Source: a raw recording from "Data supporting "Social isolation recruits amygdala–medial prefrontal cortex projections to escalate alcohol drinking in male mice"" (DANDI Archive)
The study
The authors image neurons of the basolateral amygdala (BLA) or medial prefrontal cortex in male mice, before or during social isolation, in a cued two-bottle drinking task or a resident-intruder task. They ask how isolation and the amygdala-prefrontal pathway affect alcohol drinking and neural responses to alcohol and social contact. In prefrontal recordings, BLA axon terminals are stimulated optogenetically on some trials or days.

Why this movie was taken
It is one recording of many, trial 1 of 30 in a session before isolation, with 15% alcohol and water both offered and no optogenetic stimulation. Freely moving male mouse Cohort13b-M3-2; prelimbic cortex; one-photon head-mounted miniscope through a GRIN lens. GCaMP7f brightens when a neuron is active. Left: background-filtered fluorescence. Right: rise above each pixel's 25th percentile in this clip (a difference, not dF/F). 200 frames, 0-59.7 s, about 0.3 s apart, each averaging 3 raw frames; fixed contrast. Cue light at 9.8 s signals about a minute of access; alcohol licks: 18 at 35.0-37.4 s and 30 at 41.6-44.8 s; no water licks. Motion and bleaching uncorrected; scale not recorded; picture may be rotated or mirrored; the mouse is not shown. The clip was not chosen for its content.

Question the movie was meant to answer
Does activity of prelimbic neurons change around the cue or the alcohol licks, and if so in which cells and when?

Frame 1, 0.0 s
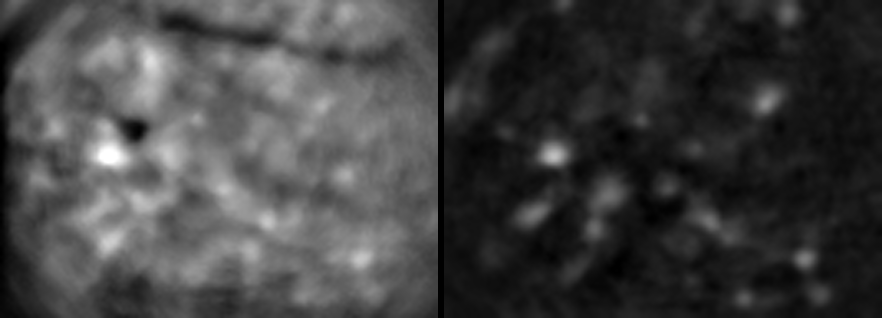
Prelimbic neurons are already sparsely active before any cue, with roughly a dozen compact, soma-sized spots standing above their own 25th-percentile level while most of the field stays near it. The strongest is a cell beside a small dark profile, probably a blood vessel; the long dark band across the tissue is probably another, since blood absorbs light and carries no GCaMP. Broader, dimmer patches may be deeper, out-of-focus cells or neuropil.

When a neuron fires, calcium enters through voltage-gated channels and binds GCaMP7f, whose fluorescence rises quickly and decays over hundreds of milliseconds or longer, so brightness is a smoothed report of recent spiking. In other work, prelimbic cortex combines thalamic, hippocampal and amygdala input with local inhibition to help guide cue-driven choice, and small, differing subsets of cells respond to each event. Here the cue comes at 9.8 s and alcohol licking at 35.0 s, with BLA terminals left unstimulated, so the trial tests the circuit's own response.

This activity is therefore ongoing, perhaps tied to movement or waiting, which cannot be seen. One frame cannot separate a transient from sustained firing, and uncorrected bleaching could inflate early signal. These cells set the baseline for judging later recruitment or suppression.

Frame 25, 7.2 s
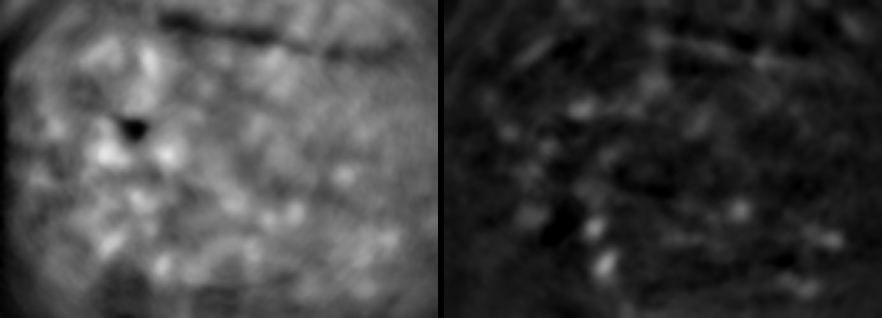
Before the cue, prelimbic activity passes from one small set of neurons to another rather than rising or falling together. The cell beside the small vessel stays bright through 1.2 s, loses about half its signal by 2.4 s and is weak by about 4 s, so its early glow was the end of a calcium transient. As it fades, a broad, dim source across that vessel comes and goes between about 1.2 and 3 s, probably a deeper cell or several overlapping ones. The bright cell on the far side of the field fades more gradually, until about 7 s, suggesting tapering firing. Meanwhile a quiet neuron appears at 4.8 s and is strong by 6.0 s, right beside a neighbour that stays active throughout, and a few others brighten elsewhere. Bleaching alone cannot explain such opposite changes.

Shifting input and local inhibition probably drive this turnover, perhaps linked to unseen movement or waiting. Cells switching on seconds before the cue show that a brightening after it need not be cue-evoked. The streak along the long vessel's edge is more likely tissue motion or a change in vessel width than firing.

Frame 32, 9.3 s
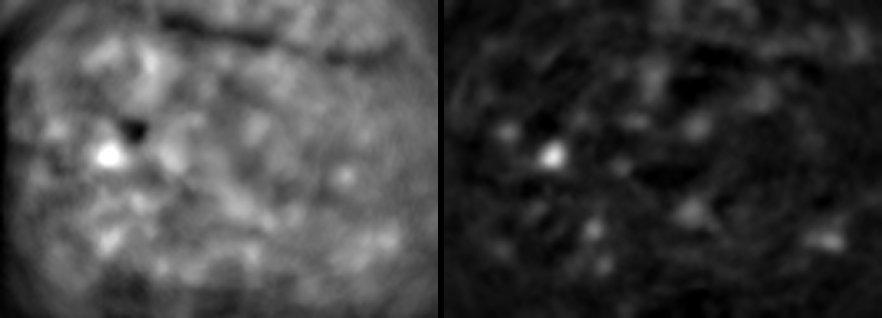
Individual prelimbic neurons keep taking turns firing, still before the cue. A mid-field neuron brightens from 7.2 to 7.8 s and then fades slowly, as expected when a brief burst ends and calcium is cleared. The cell bordering the small vessel, in the same place as the one active at the start, is at baseline at 8.1 s, begins to rise by 8.4 s, is clearly on by 8.7 s and brighter still at 9.3 s. GCaMP7f itself rises within a fraction of a second, so this climb suggests continued spiking that adds calcium faster than pumps remove it. Meanwhile the closely spaced active pair dims, the lower cell more.

The streak along the long vessel vanishes between 7.8 and 8.4 s, supporting tissue motion, so faint changes across that step are unreliable; the vessel-side cell's compact, growing signal is much harder to explain that way.

This cell's rise begins well over a second before the cue, so elevated signal just afterward could be carryover. Anticipation or unseen movement might drive it, but one trial cannot tell.

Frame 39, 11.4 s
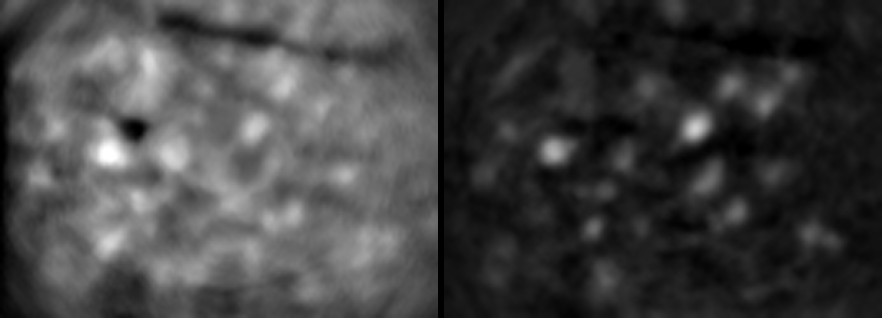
Within about two seconds of the cue, several prelimbic neurons brighten, but some of them had already fired in the seconds before it. The first addition after the 9.8 s cue is a small cell near the long vessel at 10.2 s, as its broader neighbour sharpens. A cell at one edge switches on by 10.8 s, as does another lower in the field, which had also flared near 6.5 s. The mid-field neuron that burst at 7.8 s has faded to under half that level when it climbs again, steeply through 11.1 s, and it is among the brightest by 11.4 s. The vessel-side cell slowly loses signal and the far-side pair fades.

The mid-field cell's steep rise suggests a fresh burst about a second after the cue, larger than its burst before it. That lag is long for a direct sensory response, so orienting, movement or recurrent cortical input may contribute, though a cell that fired two seconds before the cue may simply be bursting again. The elongated patch below it began by 9.6 s, so the cue did not start it. The tissue shifts slightly around the cue, but compact brightening in the filtered fluorescence too argues for real activity.

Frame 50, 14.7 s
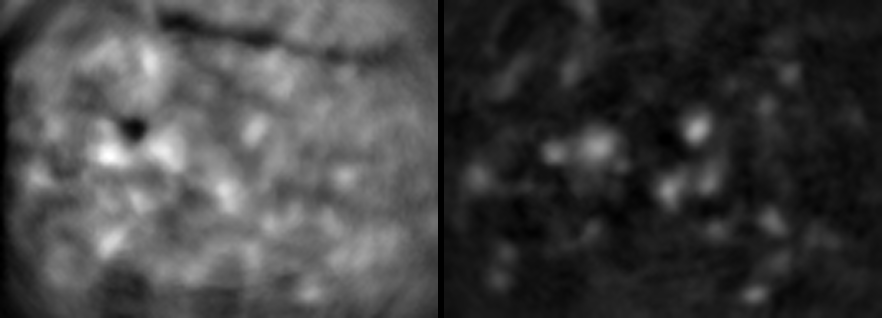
The post-cue activity does not settle into a sustained group response. The mid-field neuron keeps brightening until about 12.6 s, nearly three seconds after the cue, then declines gradually to 14.7 s. Its burst probably lasted one to two seconds, with spiking then tapering while calcium was cleared. The vessel-side cell, active since before the cue, dims to about 12.3 s, then recovers to roughly two thirds of its peak at 13.8 s before fading again, suggesting a second burst. Two cells toward the long vessel flare separately, near 12.3 and 13.2 s, and then weaken.

Other neurons take over. A broad source across the small vessel emerges at 12.6 s and grows to about 14.4 s; its blurred outline suggests a deeper cell or several overlapping ones. A compact cell at its edge flares at 13.2-13.5 s and fades by 14.7 s. A cell at the field's lower edge appears at 14.1 s, and another below the mid-field neuron brightens sharply by 14.7 s.

Such staggered onsets, 3-5 s after the cue, fit unseen approach or movement, or ongoing turnover, better than a direct response to light onset.

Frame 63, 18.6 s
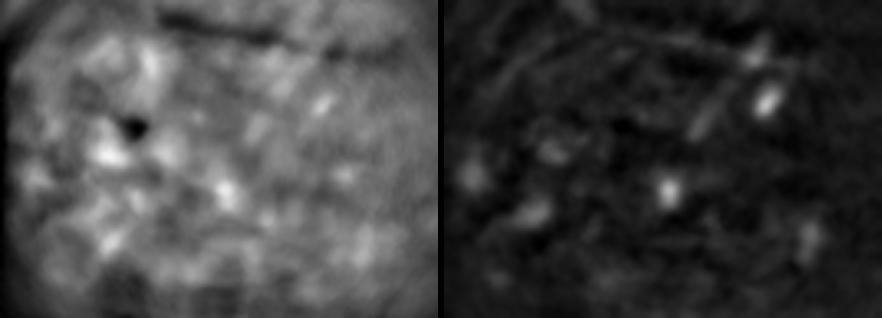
Activity continues to pass between prelimbic neurons, with no group response building 5-9 s after the cue and over 16 s before the first lick. The mid-field neuron and the broad source across the small vessel fade to little signal by 17.4 s, so neither sustains firing while access continues. The neuron below the mid-field cell surges between 15.3 and 15.9 s, stays high at 16.8 s, then declines, suggesting that renewed spiking added to its earlier rise before calcium cleared.

A source over the long vessel brightens from 15.3 s and weakens by 18.6 s. At 16.8 s a faint straight line links it toward the mid-field cell, possibly a calcium-filled dendrite, though this does not show that the two are connected. A neighbour switches on by 17.4 s and stays bright, while a cell below the small vessel emerges from 18.0 s.

The streak along the long vessel returns at 18.6 s, probably from tissue motion, so the faint linear signals then are less certain than the compact cells.

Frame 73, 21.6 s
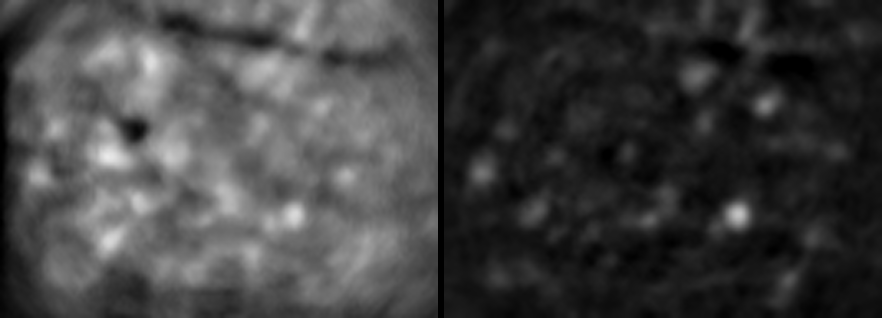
Prelimbic neurons keep handing activity on, now 9-12 s after the cue and still over 13 s before the first lick. The neuron below the mid-field cell fades to a weak signal by 21.0 s, and the bright neighbour near the long vessel declines more slowly after 19.5 s, suggesting that its spiking tapers off later. Replacements start at different times: a broader source beside the long vessel rises by 20.1 s and a cell across the vessel flares at 20.7-21.0 s. A mid-to-lower neuron, in the same place as the lower cell that brightened about a second after the cue, starts up at 20.7 s, is half risen by 21.0 s and is the brightest by 21.6 s, in the filtered fluorescence too, as expected from a fresh burst.

Probably local inhibition and shifting input keep each active set small. The vessel streak gives way to dark patches as the tissue shifts, and the faint line shortens over the same period, weakening the earlier dendrite reading. The compact neuron's burst is much less easily explained by motion.

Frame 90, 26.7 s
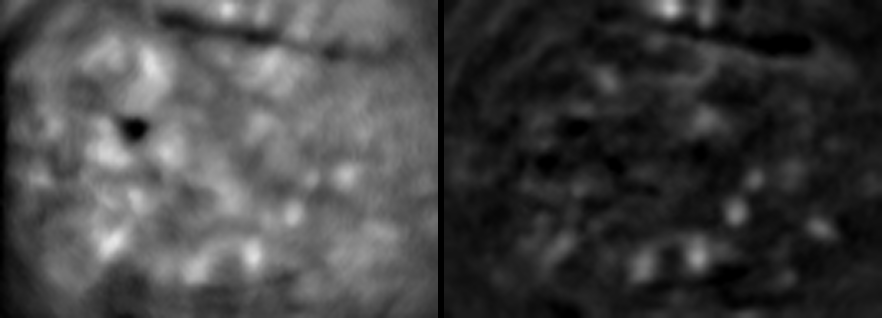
Two neighbouring prelimbic neurons now fire repeatedly instead of simply giving way to others. The cell brightest at 21.6 s loses nearly half its signal by 22.8 s, stays lower at 23.4 s, then surges again by 24.0 s, peaks near 24.3 s and is still high at 24.9 s before fading. That drop and rebound suggests two bursts with calcium clearance between them. Its close neighbour rises by 22.8 s, while the first is low, dips by 24.6 s and surges again at 25.2-25.5 s, about a second after the first cell's second peak. Their bursts alternate, so the two cells probably follow partly different inputs, and shared glow or motion is an unlikely cause.

Elsewhere, the cell at the far edge fades, a lower-edge cell peaks near 23.7 s, and a source across the long vessel strengthens by 25.8 s. Two lower-field cells stand out at 26.7 s, but dark bands appear at the same time, so tissue motion may contribute.

This is 12-17 s after the cue and over 8 s before licking, so recurring bursts alone cannot identify a cue or alcohol response.

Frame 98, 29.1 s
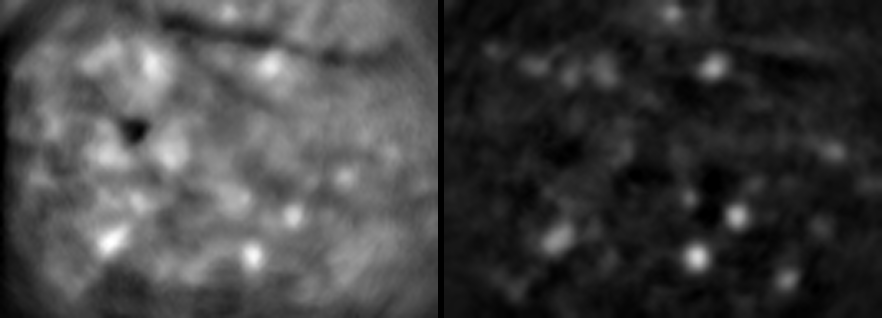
Two lower-field prelimbic neurons that both stood out at 26.7 s now diverge. One surges by 27.6 s, stays near peak to 28.2 s and then declines slowly, while its neighbour fades almost to baseline. The dark bands recede as this happens, so tissue motion cannot explain the surge. It probably reflects a burst lasting a second or less, followed by calcium clearance.

Other cells start separately. A cell beside the long vessel switches on at 27.9 s, peaks by 28.2 s and stays bright to 29.1 s, as an active cell across that vessel fades. The mid-to-lower neuron that burst at 21.6 and 24.3 s dims through 27.9 s, then brightens strongly by 28.5-28.8 s, its third burst in about seven seconds. An elongated source toward the field's edge rises by 27.6 s and holds, so its firing is probably more sustained. A dark patch beside the re-activated cell could be reduced activity, but motion or background filtering could also cause it.

Several strong cells are therefore active together about 6 s before the first lick. Unseen approach could contribute, but their staggered onsets also fit ongoing turnover.

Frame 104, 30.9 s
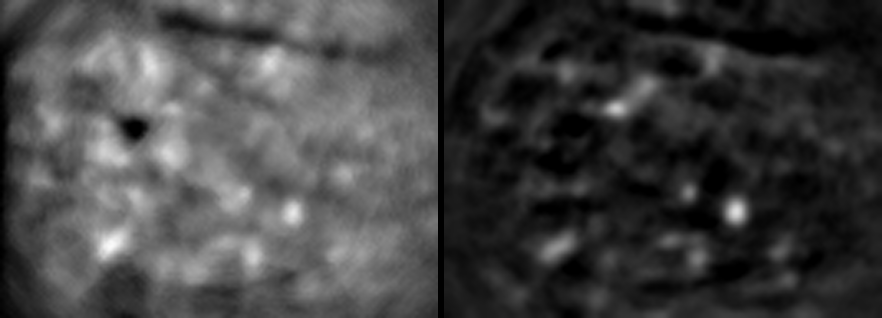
One prelimbic neuron fires again while its strongest companions quieten, so the active group seen at 29.1 s does not build toward licking, still about 4 s away. The mid-to-lower neuron, already active at 21.6, 24.3 and 28.8 s, dims slightly to about 29.7 s, then climbs between 30.0 and 30.6 s, in the filtered fluorescence too. This fourth burst probably added calcium before the previous load had cleared, and such repetition without licks marks a cell with a strong rhythm of its own or a recurring input. Meanwhile, the lower-field neuron and the cell beside the long vessel fade gradually, as expected when spiking tapers.

Between the two vessels, a compact source appears by 29.7 s and a broader neighbour soon afterward, both strengthening by 30.9 s. They could be two cells sharing input, or one cell and its process. The bridge between them becomes clear from 30.6 s, just as widespread dark patches suggest tissue motion, so their late gain and apparent link are uncertain. Their onset precedes most of that shift, making some real activity likely.

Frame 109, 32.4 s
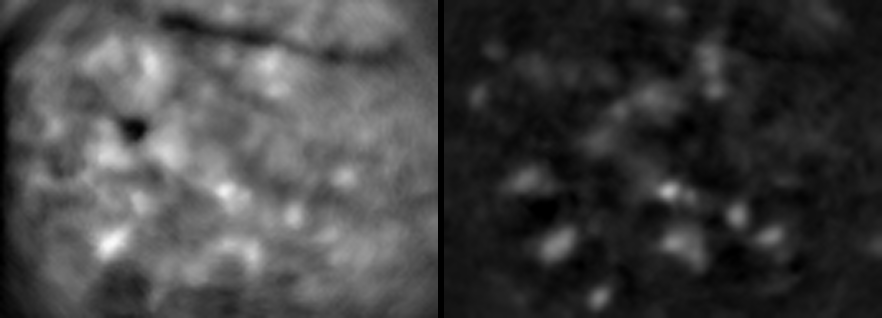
Several prelimbic neurons become active together about 3 s before the first lick, while the repeatedly bursting mid-to-lower cell steadily fades, as expected when its burst ends and calcium is cleared. Beside a small mid-field cell that was already active, a neighbour appears at 31.5 s and climbs through 32.4 s, in the filtered fluorescence too, as the first cell dims; their opposite courses suggest two separately driven neurons. This neighbour is in the same place as the neuron that surged at 15.3-16.5 s, so it too recurs. A lower-edge cell, a broad lower-field source and one below the small vessel also gain signal, joined by another lower-field cell at 32.1-32.4 s.

Many of these emerge at 31.5 s, just as the dark patches recede, so tissue motion clouds their exact onsets, but their continued growth afterward supports real firing. Between the vessels, both ends of the bridged pair and the bridge itself fade together to less than half by 32.4 s, so whether they are two cells or a cell and its process stays open.

Unseen approach to the spout might recruit this group, but earlier turnover produced similar gatherings.

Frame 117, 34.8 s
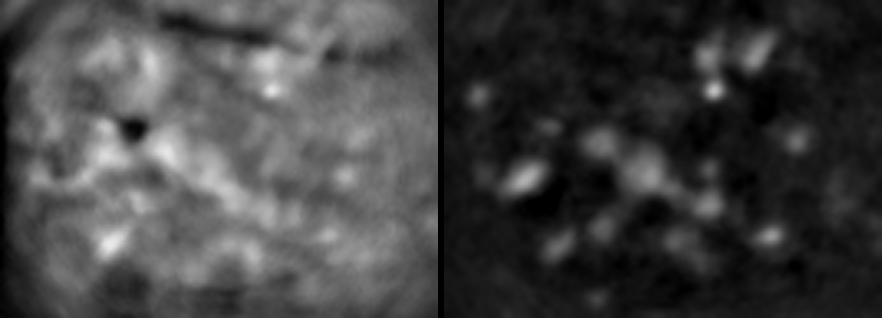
A larger, partly new group of prelimbic neurons is active just before the first lick at 35.0 s, as several of the cells seen at 32.4 s drop out. Between 32.7 and 33.3 s, the source below the small vessel and a compact cell near the long vessel surge together, in the filtered fluorescence too. The first fades after about 33.6 s, while the second stays bright to 34.8 s, so the second probably keeps spiking. A broad mid-field source grows more slowly, probably deeper or overlapping cells, as the compact cell at its edge fades.

A second wave follows by 34.5 s: a source over the long vessel, its neighbour and a far-edge cell. The vessel source interrupts the dark band, so it probably lies between lens and vessel.

These onsets precede recorded licking, so alcohol taste cannot explain them. Unseen approach or anticipation could, though earlier turnover still allows coincidence.

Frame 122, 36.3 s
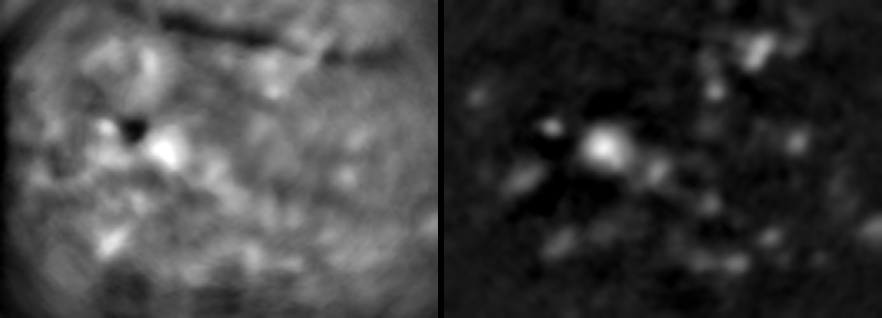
One prelimbic neuron, or a tight cluster, becomes dominant as alcohol licking begins, while most of the pre-lick group quietens. The rounded source beside the small vessel is modestly active but falling until 34.5 s, turns upward at 34.8 s, within about 0.3 s of the first lick, climbs through 35.1-35.7 s, peaks near 36.0 s and is slightly weaker by 36.3 s, in the filtered fluorescence too. A rise lasting about a second suggests sustained spiking that adds calcium faster than it is cleared. A small cell across that vessel also strengthens by 35.4 s. At the field's lower far rim, a modest source starts up only after licking does, from about 35.4 s.

The far-side elongated cell and the compact cell near the long vessel fade, while the source over that vessel peaks around 35.4-35.7 s. The broad mid-field source shrinks to a compact core, favouring overlapping sources. Dark surrounds near the strongest cell may come from background filtering, so they do not establish inhibition.

In rats, licking activates many medial prefrontal neurons, mostly in rostral prelimbic cortex (PMC3622888), so spout contact, tongue movement or taste could drive the surge. Its onset is too close to the first lick to rule out anticipation, and a source in this place brightened after 12.6 s without licking.

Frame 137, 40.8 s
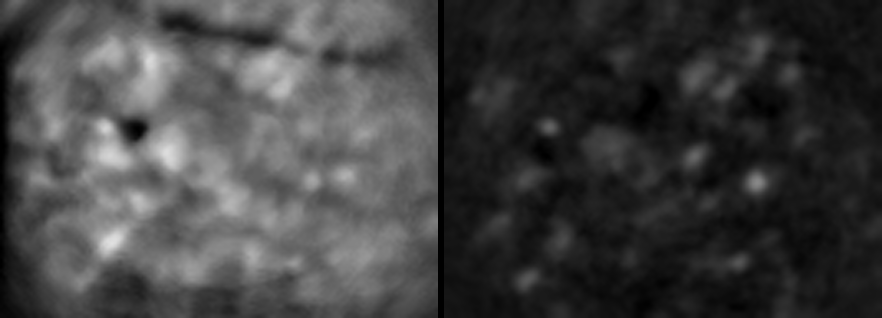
Prelimbic activity subsides across the pause between alcohol bouts, leaving the quietest field so far by about 40.5 s, after one of the busiest. The dominant source beside the small vessel weakens before licking stops at 37.4 s, then fades over more than 3 s to a faint patch. That decline is no slower than most cells' here, with time constants of a few seconds, so tapering spikes and slow calcium and indicator clearance are equally plausible.

Other neurons peak later. The small cell across that vessel, the elongated source below it and a mid-to-lower cell stay strong or gain signal to 37.2-37.8 s, then fade. The lower far-rim source that rose with licking also stays high until about 37.8 s before falling. A cell at the opposite edge brightens around 38.4 s, after the last lick, and a lower-field cell peaks then too. These could reflect swallowing, lingering taste or unseen movement, or ordinary turnover.

A compact neuron switches on at 38.7 s, dips by 40.5 s and bursts again by 40.8 s; it lies where the neuron of 23.1 and 25.2 s did. A neighbour and two dim sources near the long vessel also rise by 40.8 s. All precede the next bout at 41.6 s, so renewed drinking cannot have triggered them.

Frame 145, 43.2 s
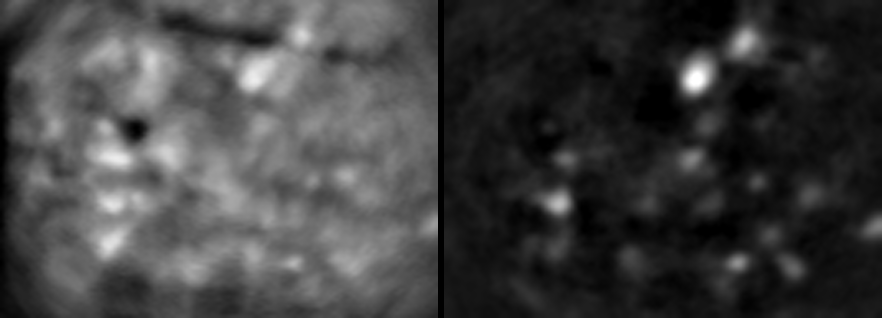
A different prelimbic neuron dominates the second alcohol bout, while the source beside the small vessel, strongest in the first, fades further. The new leader, near the long vessel, began rising at about 40.5 s, roughly a second before licking resumes at 41.6 s, and has gained over a third of its eventual signal by 41.4 s. It keeps climbing through 43.2 s, in the filtered fluorescence too. A climb this long suggests sustained spiking before and during drinking, so licking did not start it; a source in the same place also rose at 20.1 s with no licks.

A second source over the long vessel, beside the one that peaked early in the first bout, sharpens from 42.3 s. The cell below the small vessel, quiet through the first bout, rises steeply from 42.6 s, about a second into licking. Lower-field cells join by 42.0-42.3 s. So does the lower far-rim source, which brightens from 41.7 s and so rises just after lick onset in both bouts. The compact pre-bout neuron declines after 41.1 s.

These staggered gains could follow tongue movement, taste or accumulating intake. The change of leader argues against one fixed lick response, though the rim source is a candidate for one; faint streaks at 41.7 s make the weakest onsets uncertain.

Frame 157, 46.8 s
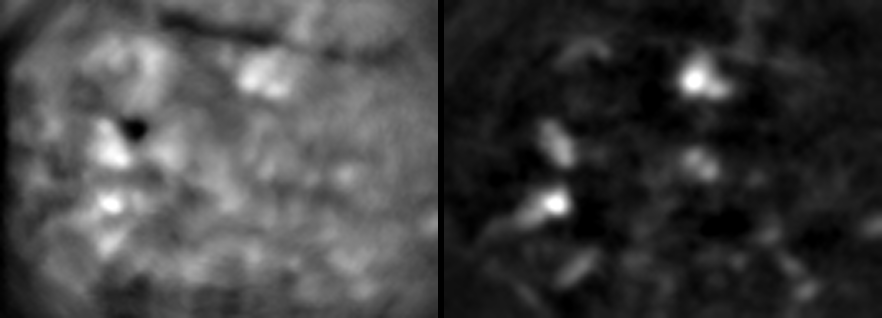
Two prelimbic neurons reach their highest signal during the alcohol bout and then only partly decline, so their activity outlasts the licks. Both centres hit the display ceiling, so their rims show the course better. The cell below the small vessel surges to a peak near 44.1 s, falls by about a quarter by 45.3 s, then levels off through 46.8 s. The leader near the long vessel peaks at about 45.0 s, as licking ends at 44.8 s, and loses roughly a sixth by 46.8 s. Cells here usually fall faster than that, so some spiking probably continues after the licks, perhaps tied to lingering taste, swallowing or unseen movement.

Their companions diverge. The source over the long vessel and several lower-field cells fade, while a source beside the small vessel brightens just after the bout, from 45.3 s, peaks near 46.0 s and is already weakening, as a small cell at its upper end starts up. A neighbour joins the leader by 46.5 s, in the filtered fluorescence too; these may mark a post-lick change in input.

Streaks along the long vessel at 45.6 and 46.8 s indicate tissue motion, so the elongated lower source and the tail on the cell below the small vessel are not secure evidence of active processes.

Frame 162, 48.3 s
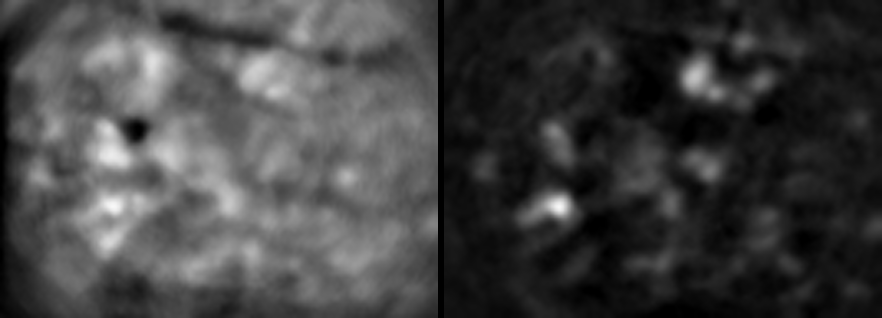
The drinking-period neurons quieten gradually, 2-3.5 s after the last lick, while other sources start up. The leader near the long vessel loses about a third of its signal from 46.8 to 48.3 s, in the filtered fluorescence too. Its neighbour is strongest near 47.1 s and then fades, so its post-lick activity was brief. The cell below the small vessel falls more slowly than the leader, so it probably keeps firing longer.

Beside the small vessel, activity passes between two adjoining cells: the lower one, bright at 46 s, loses nearly half its remaining signal, while the small one at its upper end rises to about 47.4 s and holds to 48.0 s. Together they look like one elongated source. A mid-field pair dims gently.

A compact mid-field cell emerges at 47.4 s, and a broad, diffuse source beside it grows from 47.7 s, probably deeper cells or neuropil. Another source near the long vessel becomes clear only at 48.3 s. Unseen movement away from the spout could recruit them, as could ordinary turnover.

Tissue motion may contribute to these faint gains. The thin end of the tail below the small vessel vanishes but its near part persists, perhaps a neighbouring cell.

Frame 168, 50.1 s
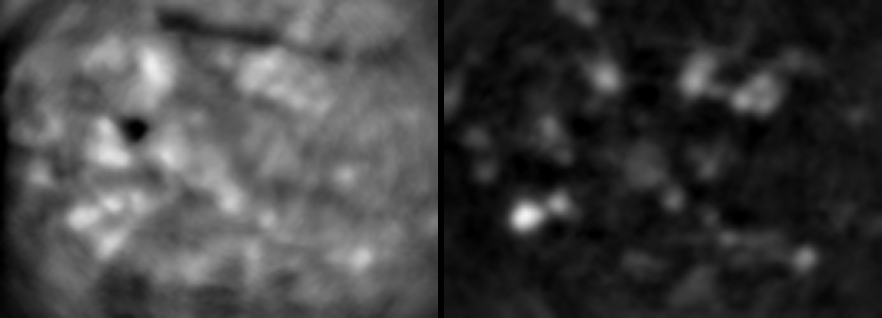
Prelimbic activity passes between adjacent neurons 3.5-5.3 s after the last lick. Below the small vessel, the cell that was strongest at 48.3 s steadily loses signal, while its close neighbour climbs from 48.6 s, overtakes it by 49.5 s and is the brightest in the field at 50.1 s, in the filtered fluorescence too. Opposite courses in two separate, stationary spots show that the near part of the "tail" was a second cell. It probably began sustained spiking as the first cell's firing tapered, although one need not drive or inhibit the other.

Near the long vessel, the drinking-period leader keeps dimming as a cluster beside it strengthens from 48.9 s. A cell between the two vessels appears at 49.5 s, and a compact lower-field cell at 49.8 s; both grow through 50.1 s. The broad mid-field source peaks near 48.9 s, then weakens.

These delayed, staggered onsets fit unseen movement or ordinary turnover better than a direct lick response.

